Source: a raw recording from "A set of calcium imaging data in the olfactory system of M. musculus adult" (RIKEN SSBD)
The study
In vivo two-photon GCaMP imaging at several levels of the adult mouse olfactory system (sensory neuron cell bodies, their axon terminals in glomeruli, mitral/tufted cells). The collection was made to compare activity during nasal airflow (natural breathing, artificial sniffing or continuous flow) and during odors at several dilutions.

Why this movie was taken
It is one trial of a benzaldehyde/valeraldehyde series with periodic or continuous airflow. Here the odor is valeraldehyde 1:100 with continuous airflow (both inferred from file labels); the odor itself may be pulsed. The series has more than one trial of this kind. The signal is thought to come from mitral/tufted cell dendrites in the olfactory bulb (inferred); GCaMP variant not recorded. Both panels show the same 509 x 24 µm strip, 0.66 µm per pixel. Top: fluorescence in gray. Bottom: dF/F against the mean of 47-52 s, blurred by 4 µm: black no change, red +30%, yellow +80%, white +150% or more, blue -25%, cyan -50%. 207 frames, 0.106 s apart, each the mean of 3 scans, cover 47.0-68.8 s of a 76 s recording. Stimulus times are not recorded; odor onset near 54 s is inferred from sampled trials of the series. No motion or bleaching correction; detector offset not subtracted.

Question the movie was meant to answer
Does calcium signal in this strip change around odor delivery under continuous airflow, and if so where, when and in which direction?

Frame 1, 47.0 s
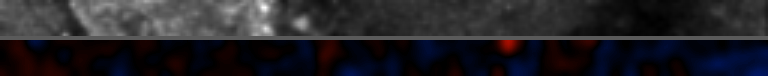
This strip most likely crosses the tufts of mitral and tufted cells, the output neurons of the olfactory bulb. Each principal cell typically sends its apical dendrite into one glomerulus, where axons of sensory neurons sharing one odorant receptor release glutamate onto it. Excitation lets calcium into the dendrites and brightens GCaMP, while periglomerular and granule cell inhibition can hold calcium down. Sensory neurons also respond to the mechanical force of airflow [PMC12506969], so under continuous flow these cells may already carry tonic drive without the usual sniff rhythm. The trial asks whether valeraldehyde adds to that drive, suppresses it, or does both in different glomeruli.

At this moment, well before the inferred odor onset, the dendrites appear to be at baseline. A densely labelled neuropil stretch, probably glomerular, is split by a thin dark gap, perhaps a vessel or a glomerular border, and ends in a few bright puncta that could be thick dendrites or small somata. Beyond it the neuropil is dimmer, which may reflect less indicator rather than less activity. Calcium deviates only in weak, scattered patches; one small focus in the dim neuropil is up about 20%, either a brief spontaneous event or photon noise, and no glomerulus-sized territory is coherently active.

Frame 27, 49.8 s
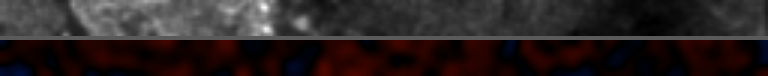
The dendritic tufts remain at baseline, with ongoing activity but no odor-like response. The dim-neuropil focus seen at 47.0 s is gone by the next frame and does not return, so it was a very brief event or noise.

Weak fluctuations, mostly under 10%, are coherent across whole stretches of neuropil. The segment outside the dark gap dips slightly until about 48.6 s, rises about 8% near 49.2-49.3 s and has nearly settled by 49.8 s. The densely labelled stretch across the gap follows its own course, dipping slightly near 47.4 s and recovering by 47.7 s, and shows no consistent relation to its neighbour. This independence argues against a simple global brightness change and favours the gap being a glomerular border.

Dendrites in one glomerulus share sensory input and are coupled electrically and by glutamate spillover, so they could drift together, perhaps under airflow-driven tonic input. Slight focal movement could also contribute. Any odor effect must exceed these fluctuations.

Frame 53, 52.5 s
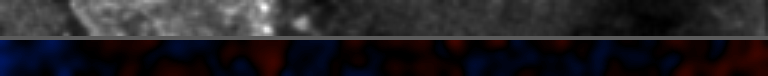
The dendrites are still at baseline shortly before the inferred odor onset, and no glomerulus-sized territory shows a sustained rise or fall. Most of the neuropil happens to be slightly above its mean at 49.6-49.8 s and parts of it slightly below by 50.2 s, but this is not a strip-wide rhythm. Over the baseline so far, the segment outside the gap, the densely labelled stretch, the dim middle neuropil and the far end fluctuate almost independently, while each is coherent within itself. Shared brightness changes would link them all, so these fluctuations support separate glomerular territories. The middle neuropil varies as one unit along its whole length of nearly 200 µm.

The fluctuations stay small. The far-end neuropil falls by about 9% at 50.7-50.8 s, is at baseline by 50.9-51.0 s and slightly positive by 52.5 s. The middle neuropil sags by about 3-4% around 51.1 s and recovers, while the segment outside the gap dips about 5% at 52.3-52.5 s. Fluctuating tonic drive or brief inhibition could produce these dips, but in dim tissue photon noise and small focal shifts could too. The dip outside the gap matters only if it persists.

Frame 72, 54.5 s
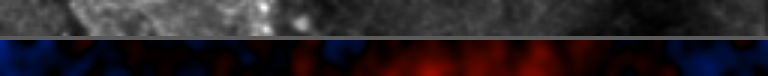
The first likely odor response begins here: dendritic tufts in the dim middle neuropil start to load calcium. This territory is patchy and within a few percent of baseline through 54.4 s, with no rise leading up to this moment, and at 54.5 s is up by about 7% on average over roughly 100-150 µm, reaching nearly 20% at its strongest. That extent is more than the typical glomerulus, whose median effective diameter is about 78 µm in young adult mice [PMC12686850], so it could be one large glomerulus or two neighbours. The rise only modestly exceeds the earlier fluctuations there. Its timing matches the inferred valeraldehyde onset, so receptor-matched sensory axons are probably beginning to release glutamate onto these dendrites, on top of any airflow-driven input.

The densely labelled dendrites stay near baseline, so a strip-wide brightness change is unlikely and the dimness of the middle neuropil does not mean it is unresponsive. Outside the dark gap, the 52.5 s dip did not persist, but calcium sags again from about 54.0 s, by 5% and briefly 9%, before the middle rises. The far end is about 3% low at 54.5 s. Interglomerular inhibition could contribute, though both dips remain near the range of earlier fluctuations.

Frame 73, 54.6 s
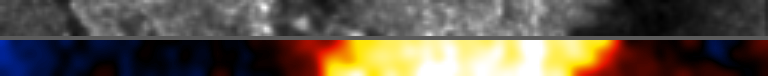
The dendrites of the middle territory now fire together: calcium jumps from about 7% to about 125% above baseline on average, and to 150% or more in places, within one frame, about 0.1 s. This confirms the 54.5 s rise as the foot of a real response. So steep and synchronous a rise suggests near-simultaneous spike bursts opening dendritic calcium channels, probably helped by NMDA receptors, electrical coupling and glutamate spillover among tufts sharing a glomerulus.

The active territory spans roughly 170-190 µm. That exceeds the largest effective diameter, 158 µm, measured across more than 11,000 young adult mouse glomeruli, although glomeruli are not spheres and can be elongated [PMC12686850]. Two adjoining glomeruli are therefore possible, but no border is visible, and the whole stretch fluctuated as one unit before the odor, so the strip may run along one long glomerulus. Steep edges and weak flanks fit recruitment confined to glomeruli, with some out-of-focus spread.

The densely labelled dendrites stay near or slightly below baseline, arguing against a strip-wide artifact. The far end is back at baseline, so its slight dip was not lasting inhibition; outside the dark gap calcium is about 9% down.

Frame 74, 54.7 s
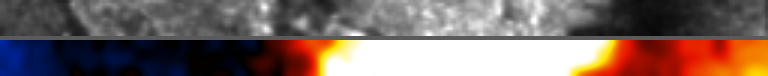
Valeraldehyde now recruits a second group of dendrites while the first is still loading calcium. In the middle territory, nearly the whole core now exceeds 150% above baseline. Its edges have moved little, so the tufts already recruited are being driven harder, by continued receptor input and firing, rather than activity spreading outward. The dF/F scale saturates here, but the unsaturated fluorescence puts the territory near 210% on average.

The far-end neuropil jumps from near baseline to almost 50% on average, more toward the strip's edge, in one frame, roughly 0.1 s after the middle territory's steep rise. Weaker signal in the very dim tissue between them, probably partly scattered light, suggests a separate glomerulus cut off by the strip's edge. Its receptors may be less sensitive to this odor, or its cells slower to reach threshold.

Dendrites outside the dark gap stay roughly 10% down, and the densely labelled stretch is slightly low. Lateral inhibition is becoming more plausible, but the dips remain small.

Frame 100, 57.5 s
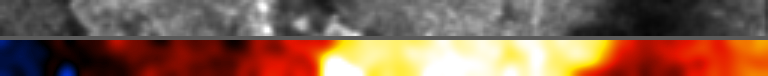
Valeraldehyde drives the middle dendrites in a regular train of bursts, one about every 0.6 s, riding on raised calcium. Middle calcium peaks at 54.8, 55.5, 56.0, 56.6 and 57.3 s, near 210-240% on average, and falls to roughly 120-150% between bursts. The far-end dendrites keep the same beat about 0.06 s later, peaking near 90-105% and sinking to about 25-40%. Peaks and troughs both slip slowly, perhaps through receptor adaptation or growing inhibition. Both territories keep a common clock that was absent before the odor, so pulsed valeraldehyde delivery is the likeliest driver; mitral and tufted cells can follow odor pulses even at 2-20 Hz [PMC9145232]. Pulses of air arriving with the odor are not excluded.

The densely labelled dendrites turn positive by 55.1 s and creep to about 10-14%, so their first dip was not lasting inhibition. On this slow rise they ripple by about 3% at the same beat but almost half a cycle out of step, lowest near the middle peaks. Scattered light from the middle would rise with it, so late weak excitation or inhibition timed to the strong bursts is more likely.

Outside the dark gap, calcium stays about 5-10% down with only a small ripple. This sustained dip exceeds the slow baseline fluctuations and favours weak lateral inhibition or lost tonic drive, though focal drift remains possible.

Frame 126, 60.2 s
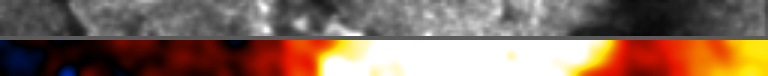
Valeraldehyde still excites the middle and far-end dendrites about 6 s after onset, in the same strict 0.6 s train. Five more bursts peak at 57.8, 58.4, 59.1, 59.6 and 60.2 s. Middle calcium reaches about 175-195% on average each time and falls to roughly 105-120% between them; peaks are modestly lower than in the first seconds while troughs barely change, so adaptation is real but mild.

The far-end dendrites follow every burst at lower amplitude, about 65-80% at peaks and 15-30% in troughs. They trail the middle by about 0.06 s, so weaker or slower drive delays them slightly. The unbroken regularity favours an external clock, such as pulsed odor delivery, over irregular centrifugal input or spontaneous bursting.

The densely labelled dendrites hold near 10%, still rippling weakly and out of step with the middle. Outside the dark gap, calcium averages about 7% down and ripples by about 3% at the same beat, recovering toward baseline roughly 0.1 s after middle peaks and sinking to about 10-13% down in between. Its sustained dip could reflect inhibition, but calcium there is not pushed down at the moment of each middle burst, so fast burst-locked inhibition from the middle is a poor fit.

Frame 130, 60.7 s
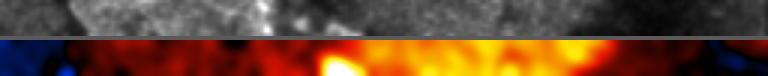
The valeraldehyde-driven dendrites now lose calcium together, as if the pulsed drive had ended. After the burst at 60.2 s both responsive territories fall quickly: the middle goes from about 175% to about 90% by 60.5 s, already below every earlier trough, and to roughly 45-80% by 60.7 s. The far-end dendrites fall from about 65% to near baseline. On the 0.6 s beat, calcium should have begun climbing again by about 60.7 s, and it has not. Odor offset therefore fits better than another between-burst trough, though active inhibition could also help. Once spiking stops, pumps and buffers probably clear dendritic calcium within this time.

One bright profile at the middle territory's near edge, probably a thick dendrite or small soma, stays above 150% although its raw fluorescence dims. It reached higher levels than its surroundings, near 270% against about 190%, and fell less between bursts, so it both starts higher and clears more slowly.

The densely labelled dendrites hold near 10-15%, arguing against a strip-wide artifact. Outside the dark gap, calcium sits about 5-10% below baseline.

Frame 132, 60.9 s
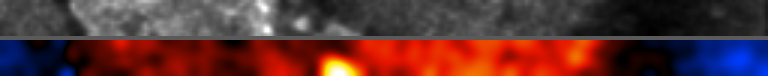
The far-end dendrites now fall below their pre-odor calcium level, so their drive has not merely stopped. From near baseline at 60.7 s, the whole territory slides to roughly 10% down and then about 12-22% down by 60.9 s. This is deeper and more coherent than its earlier dips, and suggests that these cells held some tonic calcium before the odor, perhaps from airflow or spontaneous firing, which is now suppressed. Recurrent inhibition from periglomerular or granule cells, afterhyperpolarization or reduced transmitter release from sensory axons could each do this; in such dim tissue, a small focal shift could exaggerate it.

The middle dendrites keep clearing calcium, from about 45-80% to roughly 25-45%, with the fall slowing as expected when pumps work without renewed spiking. The burst that the 0.6 s rhythm would have placed near 60.8 s does not come, so the pulsed drive has probably ended. The bright profile at their near edge also declines, its saturated core shrinking, so it lags rather than staying active. The densely labelled dendrites and the sag outside the gap barely change.

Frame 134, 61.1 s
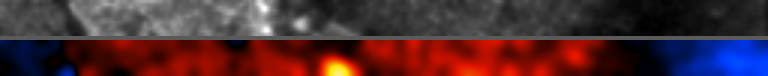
The middle dendrites keep clearing valeraldehyde-evoked calcium with no sign of a new burst, sliding from about 25-45% to roughly 10-30% above baseline. Calcium roughly halves every 0.2 s, far below the troughs between earlier bursts, which favours odor offset or a strong pause in drive. Clearance is slightly uneven: a patch between the core and a small focus near the far edge is only about 5-10% lower than its surroundings. Noise in dim tissue is enough to explain this, and the same stretch rose and pulsed in step with the rest of the territory, so it is weak evidence for a second glomerulus.

The far-end suppression holds and deepens slightly, to about 15-25% below baseline, and reaches a little toward the middle. Its persistence supports real loss of tonic calcium, through inhibition, afterhyperpolarization or reduced sensory input, but a focal shift remains possible. Its apparent spread may partly reflect less light scattered from the fading middle.

The bright profile still lags, near 100% at its brightest, consistent with slower clearance and a higher starting load. The densely labelled dendrites and the sag outside the gap change little.

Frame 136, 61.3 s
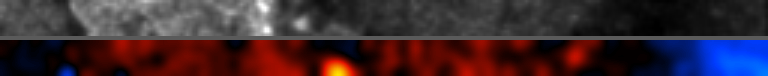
The middle dendrites are almost back to their pre-odor calcium level, with no renewed burst, so pumps and buffers are probably finishing clearance after the valeraldehyde drive ended or paused. Most of the territory slips from about 10-30% to roughly 2-20% above baseline. The patch before the far-edge focus reaches baseline first and spreads slightly, but the difference is small and dim tissue is noisy. The bright profile still lags, shrinking only a little.

The far-end dendrites stay suppressed, now about 20-30% down. The middle shows no similar undershoot, so any inhibition, afterhyperpolarization or lost tonic input acts unequally across territories, or focal drift affects the far end more.

The densely labelled dendrites hold near 10% although the middle has nearly emptied, which further rules out scattered light. Their out-of-step ripple has stopped with the bursts, so the ripple depended on the pulsed drive while the slow rise outlasts it, perhaps through slow sustained input. Outside the dark gap, the sag largely lifts by 61.2 s, perhaps inhibition easing as the odor drive ends.

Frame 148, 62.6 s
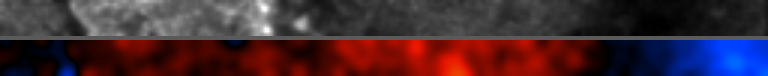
The middle dendrites stop clearing calcium and slowly begin loading it again, without the 0.6 s bursts that marked the odor drive. Their calcium bottoms out about 7% above baseline at 61.5-61.7 s, starts up around 61.9 s, and by 62.6 s is about 10-25% up across most of the territory, with a few foci near 30%. This rise fills the same roughly 180 µm and climbs over about 0.7 s, so weak, scattered firing is more likely than a synchronous burst, though it could be the foot of one. Residual odor, returning airflow drive, slow recurrent excitation or release from inhibition could each cause it; the missing rhythm argues against renewed pulsing. The patch before the far edge refills too, further weakening a two-glomerulus reading there.

The bright profile finishes its slow clearance, reaching the level of its neighbours by 62.1 s. The far-end dendrites stay 20-30% down, so the renewed drive does not reach them or is outweighed. Outside the gap, calcium swings from about 8% down at 61.7 s to 9% up at 62.1 s and back, close to the size of its pre-odor fluctuations.

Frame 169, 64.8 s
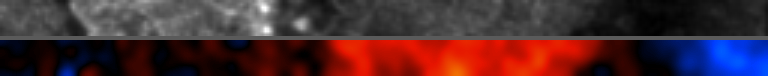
The middle dendrites settle into a slow, low-level reactivation instead of another burst, so the rise at 62.6 s was not the foot of one. Their calcium climbs from about 18% to about 26% above baseline on average by 63.3 s, slips to about 22% and then creeps up to about 28% by 64.8 s, with most of the territory at 20-35% and one focus near 50%. Scattered, unsynchronized firing that slightly outpaces clearance would produce such a plateau. Residual valeraldehyde, airflow-driven input or slow recurrent excitation could sustain it. It fills the same sharply bounded territory as the odor response, so focal drift is unlikely.

The far-end dendrites stay about 20-30% down, roughly 4 s after their suppression began. That is long for afterhyperpolarization alone and favours sustained inhibition or lost tonic input, although focal drift remains possible there.

The densely labelled dendrites slip from about 7% toward baseline as the middle rises, so their weak, slow drive is probably waning. Outside the gap, calcium only flickers around baseline.

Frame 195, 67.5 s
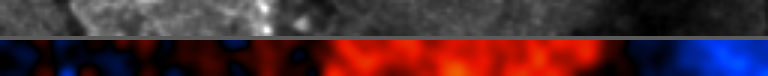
The olfactory bulb dendrites hold two opposite states, with no new burst and no return to pre-odor calcium. The middle dendrites stay about 20-35% above baseline within the same sharp borders, so low-rate firing probably now balances calcium clearance. Slow GCaMP decay cannot explain this plateau, because calcium had nearly emptied at 61.5 s before rising again. A slight high at 65.7 s and low at 66.1 s also appear outside the dark gap, so they more likely reflect shared brightness or movement than a middle-territory event.

The far-end dendrites remain about 20-25% down, only slightly recovered more than 6 s after suppression began, making afterhyperpolarization alone still less likely. Lost sensory or airflow drive, or sustained inhibition, fits better; in other imaging of these cells, suppressed calcium nearly always came with reduced glutamate input [PMC8059884]. Slow focal drift there is not excluded. Lingering valeraldehyde or a lasting circuit change could support both states.

The densely labelled dendrites hover within about 10% of baseline, so their weak response has largely ended.

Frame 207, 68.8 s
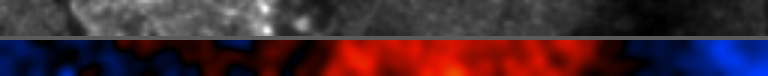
The olfactory bulb dendrites keep their opposite states to the end of the movie, though both are easing slightly. Calcium in the middle dendrites slips from about 27% to about 20-25% above baseline on average, with a brief low at 68.1-68.3 s and partial recovery at 68.4 s. This is little more than flicker, so weak firing probably still nearly balances clearance. The far-end dendrites are about 18-20% down, recovered from about 26% at their lowest, consistent with slowly fading inhibition or slowly returning tonic drive, with focal drift still possible. The densely labelled dendrites remain near baseline, arguing against strong bleaching, and the tissue outside the gap is slightly low.

With no burst in the 8 s after 60.3 s, that fall looks most like the end of the odor train. Valeraldehyde probably excited the middle strongly and the far end more weakly in ten bursts over about 6 s, leaving prolonged weak excitation and suppression, respectively. This trial alone cannot separate odor pulses from air pulses delivered with them.

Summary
Mitral/tufted cells of the olfactory bulb each gather receptor-matched sensory input through a dendritic tuft, while local interneurons restrain them. GCaMP in these presumed tufts reports the balance between calcium entry and clearance. From 47.0 to 54.4 s the dendrites showed only weak fluctuations, independent between four territories. At 54.5 s, when valeraldehyde probably arrived, the dim middle territory began loading calcium. It surged to about 125% above baseline at 54.6 s and about 210% at 54.7 s, when a second territory at the far end joined in. Both then fired in ten regular bursts, one about every 0.6 s, until 60.2 s, the far end more weakly and about 0.06 s later. The middle then cleared to about 7% above baseline by 61.5 s, while the far end fell below baseline from 60.7-60.9 s. Without another burst, the middle climbed to a plateau of about 20-35%, easing slightly by 68.8 s, and the far end recovered only from about 26% to 19% down. The densely labelled dendrites rose 10-15%, rippling out of step with the middle, and returned to baseline.

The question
Largely answered. Calcium clearly changes around the inferred odor period, in both directions. The middle territory, roughly 170-190 µm wide, rises from 54.5 s (54.6 and 54.7 s frames), pulses at 0.6 s intervals, falls steeply after 60.3 s, and holds a weaker late elevation (68.8 s). The far end rises from 54.7 s, pulses likewise, then drops below baseline (61.3 and 68.8 s). Outside the dark gap, calcium averages only about 7% down during the odor period and returns afterwards, so any suppression there is weak. A repeat trial of the same condition shows the same two responding territories, the same 0.6 s bursts, the late middle elevation and the far-end suppression. In benzaldehyde trials the far end is not excited and shows no comparable lasting suppression, so its fall is probably an after-effect of the valeraldehyde response rather than focal drift. Dips outside the gap of about 3-9% recur in all the continuous-flow trials compared, with either odor. Stimulus times are not recorded, so neither onset latency nor odor offset is established. There is no airflow-only control, and the unsubtracted detector offset makes percentages uncertain, especially in dim tissue.

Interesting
1. The responsive territories burst together every 0.6 s during the odor despite nominally continuous airflow. The rhythm is absent before and after the odor, and matches the artificial-sniff interval of the periodic trials, so pulsed odor delivery is the likeliest cause. In a periodic-flow valeraldehyde trial, airflow alone makes the tissue outside the gap pulse strongly before any odor, whereas here it ripples only about 3%, which argues against full air pulses. I am confident of the rhythm and fairly confident of its cause. Recorded odor concentration, nasal pressure and respiration would settle it.

2. After the last burst the two excited territories diverge: the middle nearly empties, then reloads, while the far end stays suppressed. Residual odor, airflow drive or recurrent excitation could reload the middle. Lost sensory drive or lasting inhibition could hold down the far end; in other imaging, suppressed mitral/tufted calcium nearly always came with reduced glutamate input [PMC8059884]. I am confident of both changes, since they repeat, but not of their causes. Imaging of sensory axon terminals or glutamate, and local GABA receptor block, would test them.

3. The densely labelled dendrites follow the same beat almost half a cycle out of step, and do so in the repeat trial. With benzaldehyde they respond more strongly and only about 0.1 s after the middle, so the valeraldehyde timing is odor-specific. Inhibition timed to the strong bursts or late weak excitation could cause it. The ripple is only about 3%, so its cause is a guess; faster imaging with GABA receptor block would test it.

4. The bright profile at the middle territory's near edge clears last, reaching its neighbours' level only by 62.1 s. It reached higher calcium, near 270%, and then roughly halved every 0.4 s against about 0.2 s for its surroundings. It may be a small soma or thick dendrite with less membrane per volume for pumps, or a cell that fires longer. A z-stack with electrical recording would separate these.

